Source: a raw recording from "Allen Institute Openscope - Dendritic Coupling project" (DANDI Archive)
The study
Awake head-fixed mice, free to run on a wheel, watch visual patterns while a dual-beam two-photon mesoscope images two depths of visual cortex at once. The project asks whether coupling between apical dendrites and somata depends on how well visual input matches predictions.

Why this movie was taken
It is one of many recordings, not chosen for its content, and has no pattern violations. Male mouse 660986, 77 days old (Rbp4-Cre;Camk2a-tTA;Ai93), lateromedial visual area. Layer 5 pyramidal neurons express GCaMP6f, brighter when calcium rises with activity. Left: nominal depth 20 µm, aimed at apical dendrites; right: 375 µm, aimed at cell bodies. A bright cell can ghost at the same spot in the other panel. Blank screen 0 to 9.9 s, then Gabor sequences to 42.5 s (four 0.3 s images and a 0.3 s blank, every 1.5 s). Running was recorded from about 11 to 34 s, at 2.1 s means up to 9 cm/s, otherwise about 0. The 160 frames span 42.55 s; each averages 3 raw frames (about 0.27 s), so single images are barely resolved. Authors motion-corrected and denoised it; contrast is fixed separately per panel, gamma 0.7. Scale not recorded; the view may be rotated or mirrored.

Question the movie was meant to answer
Does fluorescence in either plane change over time, and is any change related to the visual sequences, running or the other plane?

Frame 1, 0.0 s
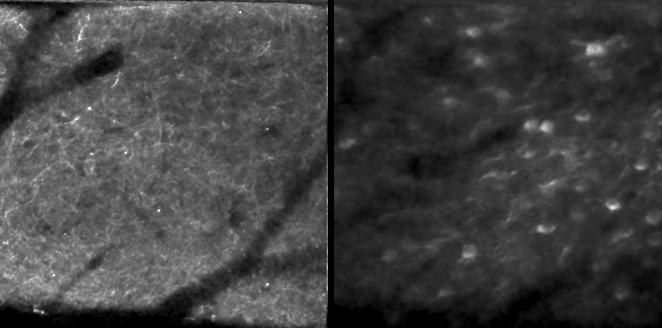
The tissue is lateromedial visual cortex, imaged in an awake mouse at two depths of the same layer 5 pyramidal population. Each of these neurons has a soma deep in the cortex and sends an apical dendrite toward the pia, where it branches into a tuft in layer 1. From other work, somata and basal dendrites receive much of the feedforward and local drive, while tufts receive much of the long-range feedback. Dendritic calcium spikes and back-propagating action potentials can link the two compartments. The experiment asks whether that link changes with how predictable the visual input is; here the sequences contain no violations.

In the superficial plane, GCaMP6f fills a dense felt of fine processes with a few brighter threads and puncta, probably tuft branches and small dendritic or axonal profiles. Unlabelled blood vessels cut through it as dark bands. In the deep plane, scattered somata stand out from dim neuropil, several as rings or crescents because the indicator is largely kept out of the nucleus.

The screen is blank and the mouse is essentially still, so this is a spontaneous baseline. A bright soma could be active or simply express more GCaMP6f; one frame cannot separate these, nor match a soma to its tuft.

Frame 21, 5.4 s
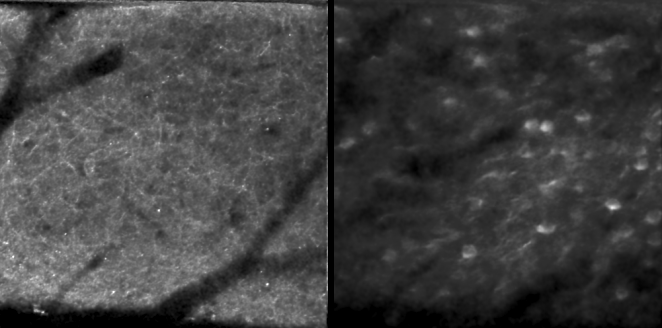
Individual layer 5 neurons fire spontaneously and asynchronously while the screen is blank and the mouse is still. The soma with side processes in the upper deep plane, bright at the start, is still bright at 0.8 s but has faded to a dim outline by 1.9 s, so part of its initial brightness was a calcium transient, probably from a spike burst. Two other somata light up near 4.5 s and are fading by 5.4 s. The adjacent pair and several cup-shaped somata barely change, which fits steady resting fluorescence.

The superficial processes are active too, but more briefly. The bright threads seen at first are gone by 0.8 s. At 1.3 s a thread toward the upper border and several segments around the lower vessel flash together and are nearly dark by 1.9 s; a row of segments along the upper border follows, peaking near 2.9 s. Separated segments that flash together could be branches of one tuft, or labelled axons. Only the opening threads coincide with a soma event, because they fade while the upper soma does, and one coincidence at the edge of the recording cannot establish a pair. A tuft can also lie laterally away from its soma or outside the field.

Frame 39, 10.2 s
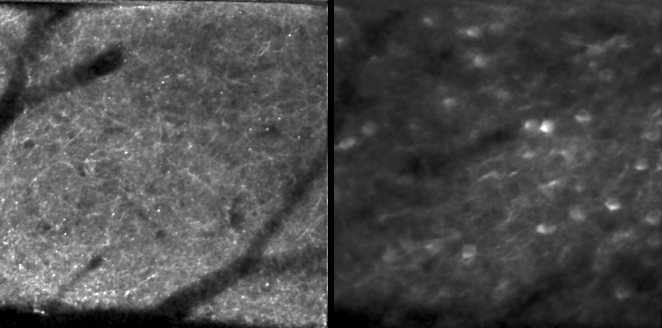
Around the moment the first Gabor sequence starts, the population shifts from scattered single-cell activity toward a broader rise in calcium. Until then, spontaneous firing continues one cell at a time: the soma just below the adjacent pair brightens at 7.0 s and fades by 8.6 s, and another near the vessel-side edge flares at 9.1 s and is dim again by 10.2 s. Thin superficial segments beyond the large vessel flash together at 8.8 to 9.1 s, some of them for the second time since 1.3 s.

At 10.2 s, about 0.3 s after the blank ends, the whole superficial felt is about a fifth brighter than during the blank, in proportion to its resting brightness, and many puncta stand out. In the deep plane one of the pair brightens and a dim soma nearby becomes visible. Much of the deep rise is a haze that fills the vessel shadows as well, so it probably includes out-of-focus light or bleed from the superficial plane; steady somata keep their contrast above it, which argues against a depth shift. This fits a visual onset response, but rising arousal before the running recorded from about 11 s could do the same. In other recordings of this dataset, one mouse that stayed still showed a similar rise at this moment and another did not.

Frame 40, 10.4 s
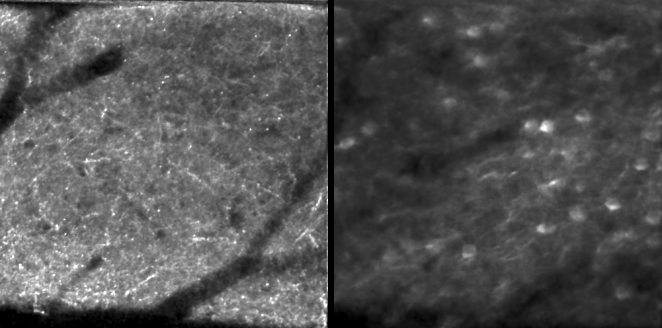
The first sequence drives a diffuse peak across both planes, and several thin superficial processes become active on top of it, about 0.5 s after onset. The superficial felt now sits about a third above its blank-screen level, puncta included. A thread beside the large vessel, faint at 10.2 s, now stands out along much of its length. Oblique segments across the vessel brighten too, as do short branched pieces farther away in the same plane. The diffuse gain scales with resting brightness, as expected from many weakly active fine profiles, and the field does not move, so a focus shift is an unlikely cause.

The elongated shapes suggest calcium entering stretches of tuft dendrite, though labelled axons remain possible. The separated segments could be branches of one tuft sharing a dendritic spike or back-propagating spikes, or tufts of several neurons recruited by the same visual or arousal-related input. Most deep somata gain little beyond the haze around them; only the elongated soma below the pair and one near the upper border brighten slightly. That does not show uncoupled dendrites, because the parent somata may lie deeper or outside the field.

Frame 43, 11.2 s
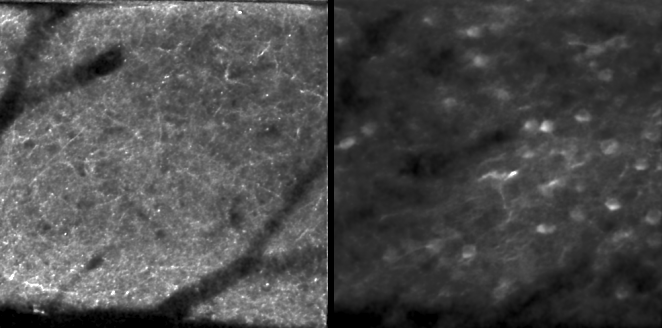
Activity passes from one set of processes to another rather than rising together, so the tissue is recruiting different dendrites or cells in turn. In the superficial plane, the threads that flashed around the large vessel persist at 10.7 s but have largely faded by 11.0 s. Other short branches, far from them toward the upper edge, emerge at 11.0 s and strengthen by 11.2 s. Such turnover argues against a single event shared by all these branches.

In the deep plane, a branched process below the pair brightens slightly at 11.0 s and sharply by 11.2 s, its thin side branch included. Continuous branches lighting together suggest spiking in one neuron whose dendrites lie in this plane. A ring-shaped soma nearby also appears, while the "elongated soma" fades; its narrow bright core may instead be an obliquely crossing dendrite.

These rises coincide with both the end of the first sequence and the recorded running onset, so neither cause can be singled out.

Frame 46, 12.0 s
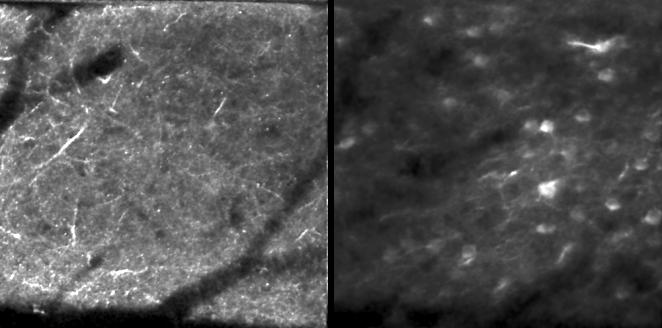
The network is recruiting a new and stronger set of neurons and dendrites in both layers, about 0.4 to 0.6 s after the second sequence began. Superficially, the earlier upper branches fade by 11.5 s. At 11.8 s four thick, separated segments light together, from beyond the upper vessel to mid-field, along with threads near the large vessel. By 12.0 s calcium is visible along more of the long oblique thread, while new stretches appear lower down.

In the deep plane, an elongated upper neuron brightens along its process at 11.8 s, then in its cell body by 12.0 s. It overlaps the boxy soma that was active at the start but lights a different outline, so it is probably a neighbouring cell. Thin processes gain calcium faster than a soma, so this order does not prove a dendritic origin. Below the pair, a rounded soma with processes flares abruptly, probably a spike burst, so the "elongated soma" is a real cell body, perhaps with a dendrite crossing it.

The delay resembles the first response, but the mouse is now running, so vision and arousal remain entangled. Near-simultaneous rises suggest shared drive, not matched soma and tuft.

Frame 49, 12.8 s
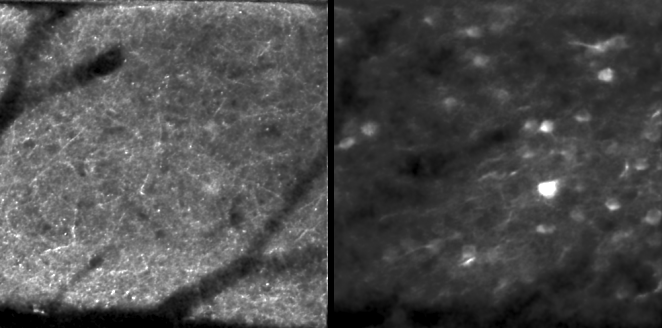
The brief, widespread activity in superficial processes is ending, while a few deep somata keep a high calcium level. Superficially, many threads are still lit at 12.3 s, with added branches lower down, but most have dimmed by 12.6 s and few remain by 12.8 s, near the blank that ends the second sequence. A vessel segment also becomes clearer, so a small depth shift during running may exaggerate the loss.

In the deep plane, the upper neuron fades by 12.6 s, while the soma just below it flares at 12.3 s and is declining by 12.8 s. The soma below the pair climbs further at 12.3 s and stays display-saturated, which suggests a stronger or longer spike burst. Thin processes usually clear calcium faster than cell bodies, so the mismatch does not show uncoupling. Diffuse superficial patches lie over the brightest somata and are probably their ghosts, not tuft responses.

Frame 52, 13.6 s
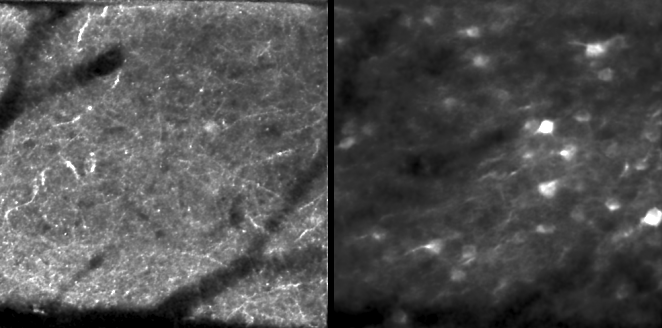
A third wave of activity recruits layer 5 neurons and superficial dendrites soon after the third sequence begins near 12.9 s. In the superficial plane, one long straight thread toward the far side lights first at 13.1 s and is fading by 13.6 s. Thick, beaded segments on both sides of the upper vessel appear at 13.4 s and brighten sharply together by 13.6 s. Several of these are the same segments that were bright at 0.0 s, so they have now been active together twice, probably as branches of one tuft filled by dendritic or back-propagating spikes.

In the deep plane, the brighter cell of the pair, a soma just below it and one at the field edge near the ring-shaped cell rise from 13.4 s, probably with spike bursts, while the soma that saturated earlier decays over about a second without refiring. The lower neuron and a soma near it also flare at 13.4 s. The boxy upper soma fires again at 13.6 s; it too was bright at 0.0 s, which makes it a candidate partner for the beaded segments. Two coincidences, the second amid many active cells, are not proof. The superficial patches track the somata beneath them, supporting the ghost reading.

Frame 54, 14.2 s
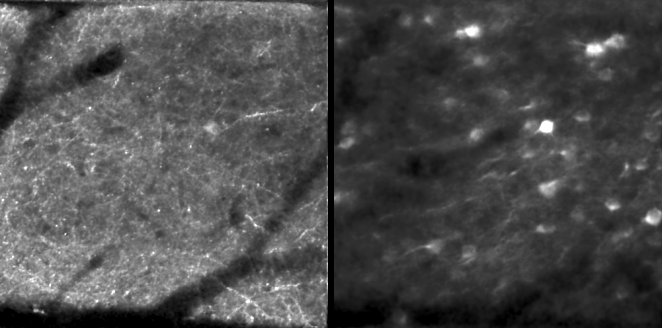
Layer 5 neurons are being recruited in turn rather than all returning to rest as the third sequence ends. In the superficial plane, the beaded segments around the upper vessel stay bright at 13.9 s and drop together by 14.2 s, which strengthens the case that they shared one brief dendritic event. Branches beyond the large lower vessel brighten at 13.9 s. By 14.2 s the long straight thread near the brightest soma's ghost, which led this wave at 13.1 s, lights again along its length. No matching line appears in the deep plane, so this thread is not a ghost.

In the deep plane, a soma near the upper border flares at 13.9 s. By 14.2 s, a cell or large process beside the boxy upper soma and a soma next to the dark vessel band join it, probably with new spikes. Thin processes above the pair and lower in the plane peak at 13.9 s, while the soma below the pair decays. The boxy upper soma is still bright after the beaded segments have gone, as expected because cell bodies clear calcium more slowly than thin branches. Late images, the blank or running could drive these late recruits.

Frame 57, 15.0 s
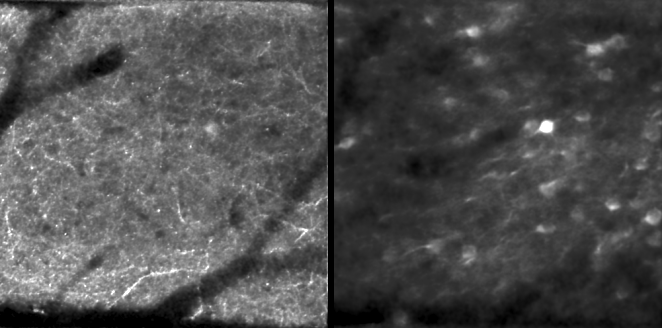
Superficial processes pause and then surge again about 0.6 s after the fourth sequence begins near 14.4 s, while most deep somata clear calcium. The long thread lit at 14.2 s is largely gone by 14.5 s, and only weak branches show at 14.7 s. By 15.0 s a long curved process near the lower edge, a short one in mid-field, threads at the far side and branches beyond the large vessel are bright together. These are mostly different branches from last cycle, so shared input probably recruits changing sets of tufts or axons. A similar delay across four cycles favours visual drive, perhaps amplified by running.

In the deep plane, the boxy upper soma, the soma beside the vessel and the one near the upper border decline without clear refiring, each having answered one sequence and not the next. The brighter cell of the pair stays saturated, and diffuse neuropil below it rises slightly at 15.0 s, probably from many weakly active processes.

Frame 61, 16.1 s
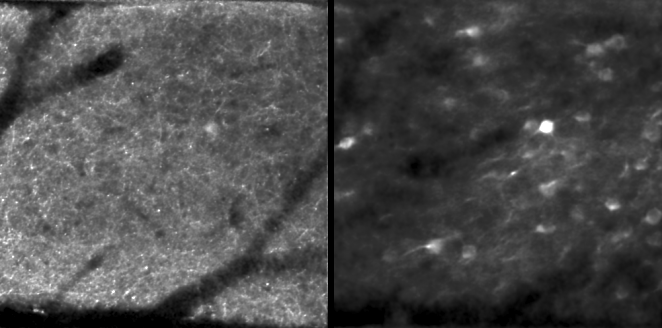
The fourth wave peaks and ends in the superficial processes, while several deep somata rise slightly later and hold calcium longer. Superficially, the curved process near the lower edge and the branches beyond the large vessel strengthen at 15.3 s, and others join there. All weaken by 15.8 s, during the blank, and are nearly gone by 16.1 s, as expected when spiking stops and thin processes clear calcium quickly. The fifth sequence is only about 0.2 s old, so its response may not have developed.

In the deep plane, a soma at the vessel-side edge, opposite the edge cell of the third wave, flares from 15.3 s, and the lower neuron fills with calcium, including its tapering process, by 15.5 s, probably from spike bursts. A small spot lights at 15.5 s, perhaps a dendrite crossing the plane. The curved process was active before the lower soma rose, but slow somatic calcium could explain this lag, and nothing shows they belong to one cell. The saturated cell's superficial ghost brightens until about 15.5 s then dims, suggesting that it fired again despite its clipped display.

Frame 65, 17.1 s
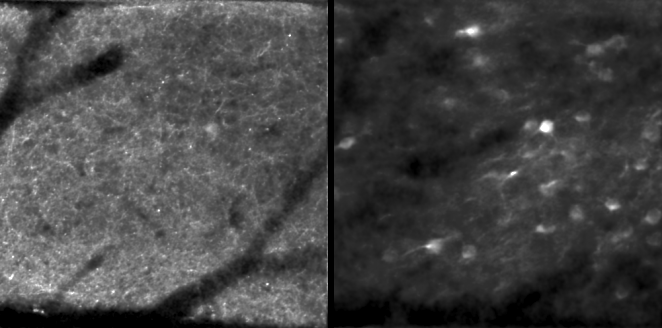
The fifth sequence recruits only a small, brief set of superficial processes, while a few layer 5 neurons fire in succession below. About 0.4 s after onset, at 16.3 s, short branches in the upper half and a thread toward the far side light up. Many persist at 16.6 s, when fine lines along the upper border join, and nearly all are fading by 16.9 s; no broad surge like those of the first four sequences follows. The superficial response is therefore neither fixed in strength nor in timing. Adaptation, different images or changing arousal could explain this.

In the deep plane, the elongated soma near the upper border brightens from 16.3 s and peaks at 16.6 s, when the lower neuron and its tapering process also rise again. A dim round soma then appears at 16.9 s. Each probably fired a short burst. The small spot dims, then brightens at 17.1 s together with fine processes joined to it, supporting a dendrite crossing the plane. The brighter cell of the pair shrinks slightly in its clipped area, consistent with slow calcium clearance.

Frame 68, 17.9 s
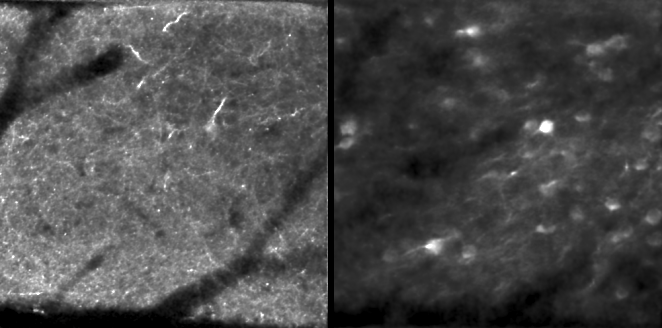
The sixth sequence, beginning near 17.4 s, recruits a strong but sparse set of superficial processes after the weak fifth response. The superficial plane is quiet at 17.4 s. At 17.7 s, smooth, thick segments beside and beyond the upper vessel, another next to the bright soma's ghost and thin threads farther across rise together, and all are brighter by 17.9 s. Four of the thick segments are the ones that lit together at 11.8 s, also about 0.4 s into a sequence. The same separated set rising twice suggests branches of one tuft filled by dendritic or back-propagating spikes rather than chance company; several tufts with one shared input cannot be excluded. The delay again favours visual drive, though running remains a possible contributor.

In the deep plane, a soma directly beside the vessel-side edge cell appears at 17.7 s and stays lit, and the lower neuron brightens by 17.9 s, probably with new spikes. The small spot and its joined branches peak earlier, at 17.4 s, then fade together, further supporting a dendrite whose event began before this sequence.

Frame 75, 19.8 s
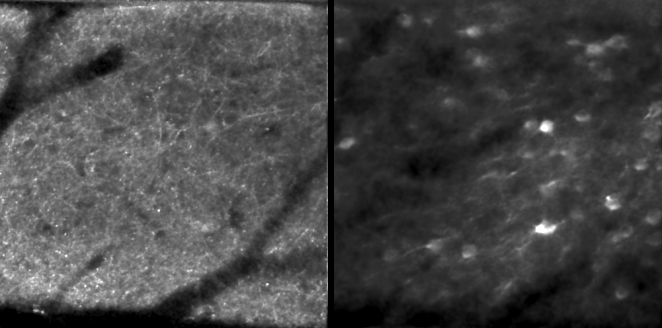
A layer 5 neuron that had been nearly steady fires strongly, while the sixth superficial response ends and the seventh recruits very few processes. The cup-shaped soma in the lower deep plane holds its crescent until 19.5 s, then saturates by 19.8 s with thin processes lit on both sides, probably a spike burst also invading its dendrites. Its earlier steadiness therefore reflected quiet, not inability to respond. A faint superficial patch at the same spot is probably its ghost.

Superficially, the thick segments fade together from 18.2 s and are nearly gone by 18.7 s, fitting one brief shared event. A small cluster of short segments then flashes at 19.0 s, only 0.1 s into the seventh sequence and so probably too early to answer it. At 19.3 s, about 0.4 s after onset, the long straight thread last active at 14.2 s lights once more, then fades by 19.8 s without a broader surge.

In the deep plane, the vessel-side edge soma flares at 18.5 s and decays, the lower neuron dims, and a soma on the opposite side is brighter from 19.3 s. These staggered times suggest cell-specific drive, though running still confounds a visual cause.

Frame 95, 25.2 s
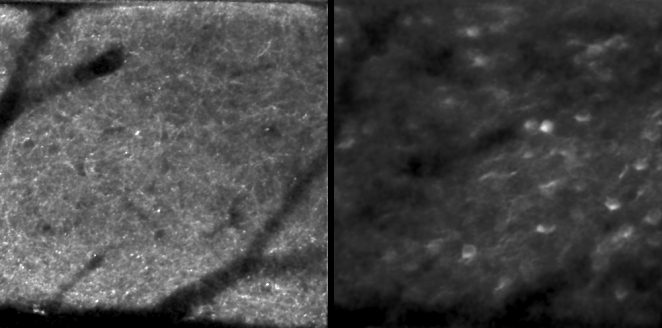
Activity becomes sparser, but layer 5 still answers the eighth and ninth sequences with brief events in both planes. In the eighth, a short smooth process flashes, peaking at 20.6 s, as the straight thread relights, brightest along its length at 20.9 s. The lower neuron, a ring-shaped soma and the brighter cell of the pair rise with them by 21.1 s, and a thick process beyond the large vessel stays lit until 21.7 s. In the ninth, the superficial plane is still quiet at 22.5 s, but at 22.7 s short segments near the upper vessel and toward the vessel-side edge light together, and a soma touching the boxy upper one flares, saturating by 23.0 s. That delay, about 0.8 s, matches earlier waves.

The tenth sequence recruits little: one short segment at 24.4 s, while a mid-field thread lit since 21.4 s lingers faintly. The ring-shaped soma fires again at 24.1 s, 0.7 s after onset, as in the eighth sequence. The cup-shaped soma clears its calcium to the earlier crescent by 21.7 s, and the pair's cell falls slowly below saturation by 25.2 s. A thin process near the edge brightens at 22.5 s without an obvious parent soma. Adaptation or lower arousal could explain the thinning. No clear soma–tuft pairing emerges.

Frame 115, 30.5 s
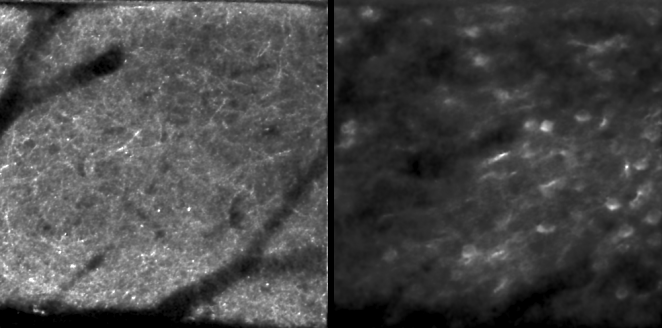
Layer 5 processes and neurons return to brief, strong events, with a different set active in each sequence and quiet between. At 26.8 to 27.0 s, about 0.4 to 0.6 s into the twelfth sequence, a branched process below the pair saturates along with its descending branch, after a spot on it lit at 25.7 s. The straight superficial thread and thick segments near the lower edge flare too, probably dendritic events. All are nearly dark by 27.8 s, during the blank. At 28.4 to 28.6 s superficial branches light at the upper border and far side, the small soma below the pair's brighter cell fires and the elongated upper neuron rises; the ring-shaped soma follows at 28.9 s, again late in the cycle. Most have faded by 29.7 s. The strongest superficial wave since the fourth sequence peaks at 30.2 s, 0.8 s into the fourteenth, with branching threads at the far side and fine processes in mid-field and near the lower edge, while thin deep processes light with it. By 30.5 s it is ebbing.

The active frames fall mid-sequence and the quiet ones early or in a blank, which favours visual drive, while running is still recorded. Activity at both depths in the same cycles suggests shared input, but the superficial branches do not overlie the deep events, so they are neither ghosts of them nor shown to belong to those cells.

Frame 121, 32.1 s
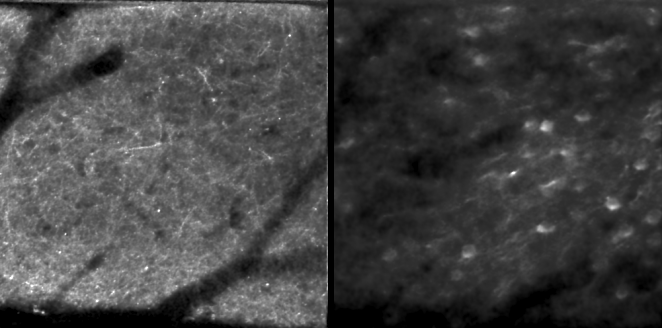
Another brief wave of activity crosses both layers during the fifteenth sequence, which begins near 30.9 s, and the deep plane brightens first. The superficial plane is quiet from 30.8 to 31.3 s, spanning the blank. At 31.6 s four separated, smooth segments light up together, are still bright at about 31.8 s and fade together by 32.1 s, as the next blank begins. This shared time course suggests branches of one tuft filled by a dendritic or back-propagating spike, or several tufts with common input.

In the deep plane, the small cell below the pair that fired at 13.6 and 28.6 s and a spot on the shoulder of a lower soma rise at 31.3 s, peak at 31.6 s and fade quickly; that lower soma brightens modestly. The shoulder spot is small enough to be a dendrite crossing the plane. The deep lead is one frame, about 0.27 s, far longer than a spike needs to back-propagate, so it points to separate cells or inputs rather than to spikes travelling outward. Other deep processes and the ring-shaped soma rise earlier, around 30.8 to 31.0 s, so not all of this activity follows the sequence. The delay again favours visual drive, with running still recorded.

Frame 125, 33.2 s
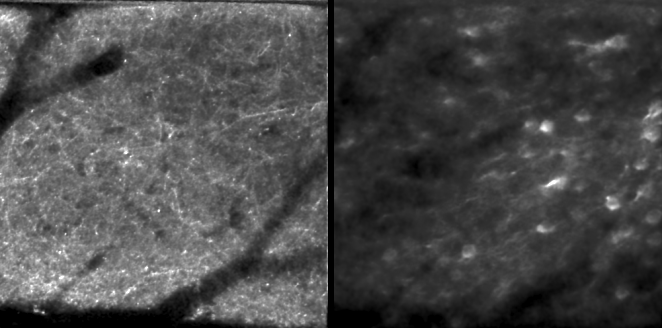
The sixteenth sequence, beginning near 32.4 s, recruits several dendrites and layer 5 somata in both planes. The previous superficial segments and the compact deep cell are nearly dark by 32.6 s. A mid-field cluster of puncta then lights superficially, followed at 33.2 s by fine branches near the lower edge and by the long straight thread toward the far side, already active in several earlier sequences. Neither the puncta nor the thread has a matching deep structure, so they are not ghosts.

In the deep plane, a small process peaks at 32.6 to 32.9 s and fades. Processes at the field edge flare at 32.9 s, and the soma beside them follows at 33.2 s. The elongated soma and the elongated upper neuron also rise over these frames, their cell bodies filling last, probably from spike bursts with slower somatic calcium. The renewed mid-sequence timing favours visual drive, but running is still recorded and the deep-first order of the last wave does not recur clearly.

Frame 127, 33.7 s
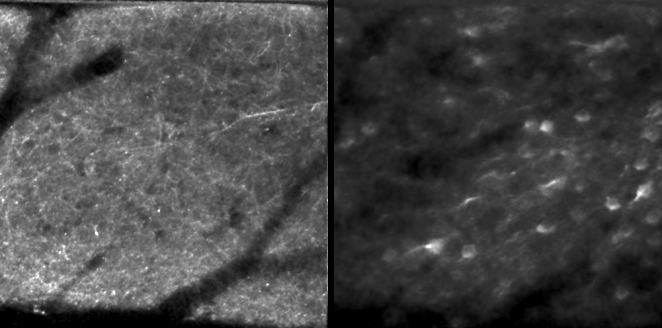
The sixteenth-sequence wave peaks and then clears from most superficial processes, while a few layer 5 neurons fill with calcium late, into the blank that starts near 33.6 s. At 33.5 s superficial activity is the most widespread since the fourth sequence. The straight thread brightens along its whole length then, suggesting one dendrite or axon active throughout, and is weaker but still lit at 33.7 s. Short segments near the lower edge and in mid-field peak at 33.5 s and have mostly faded by 33.7 s.

In the deep plane, the field-edge cells and the elongated soma decay. A soma with a tapering process near the deep vessel flares at 33.5 s, and the lower neuron begins rising then and is far brighter by 33.7 s, probably with spike bursts. The lower neuron lies close beneath the short superficial segments, which fade as it climbs, so they are not its ghost. They could belong to its tuft, with slow somatic calcium explaining the lag, but one coincidence does not establish a pair. Running is only now ending, so it still cannot be excluded.

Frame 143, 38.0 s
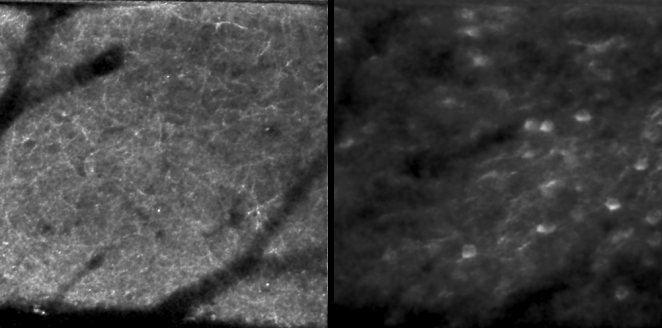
Brief dendritic and somatic activity continues after the recorded running stops near 34 s, so locomotion is not required for it, though it recruits far fewer processes than the waves just before, as lower arousal or adaptation would predict. A soma near the vessel-side edge flares at 34.0 s, in the first images of the seventeenth sequence. The two late-firing deep neurons have largely cleared their calcium by 34.5 s. About then, 0.6 s into the sequence, the soma just below the pair fires and takes over a second to fade, leaving its nucleus dark. In the next sequence, a soma beyond the deep vessel flares alone at 35.9 s and is dim by 36.7 s.

Superficially, different short segments light at 34.5, 35.9 and 37.2 s, with quiet near the blanks at 35.1 and 36.7 s. This phase pattern favours visual drive, but isolated flashes also occurred on the blank screen, and the events are few. From 37.2 s fine branches radiate beside the large vessel, joined by 37.7 s by a branched thread near the upper border, perhaps tuft branches. In the deep plane a small cup-shaped soma beside the pair flares briefly at 37.7 s and is dimming by 38.0 s, while short thin processes light. These overlap in time only, and other parent cells may lie outside the imaged plane, so neither coupling nor its absence is shown.

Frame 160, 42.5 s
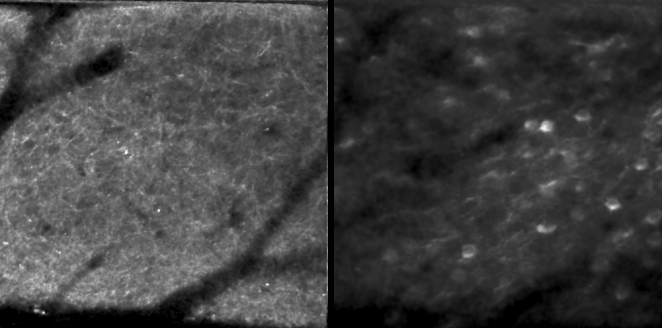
Layer 5 activity becomes sparse again, with isolated cells and processes firing at varying points in the visual cycle. The fine superficial branches active at 38.0 s are dark by 38.8 s, and both planes stay almost silent through the whole twentieth sequence, from 38.5 to 39.6 s. At 40.1 s a soma just below a steady ring-shaped cell low in the deep plane begins to flare, peaking at 40.4 s; another is lit toward the vessel-side edge from 39.9 s, and the straight superficial thread lights once more. These start within about 0.2 s of sequence onset, so they may be spontaneous or very early responses. The first soma clears calcium slowly, probably after a spike burst, and is faint by 42.5 s. A deep process and a dim soma near the cup-shaped one flash at 40.9 s, and a short superficial segment at 41.7 s. Mid-field puncta glow around 41.5 s. The pair's brighter cell fires at 42.0 to 42.3 s, 0.6 to 0.9 s into the last sequence, reaching saturation, and is already dimming at 42.5 s; the puncta do not overlie it.

Overall, calcium changes clearly at both depths. Visual timing recurs but response size does not, running is not required, and no soma–tuft pair can be established.

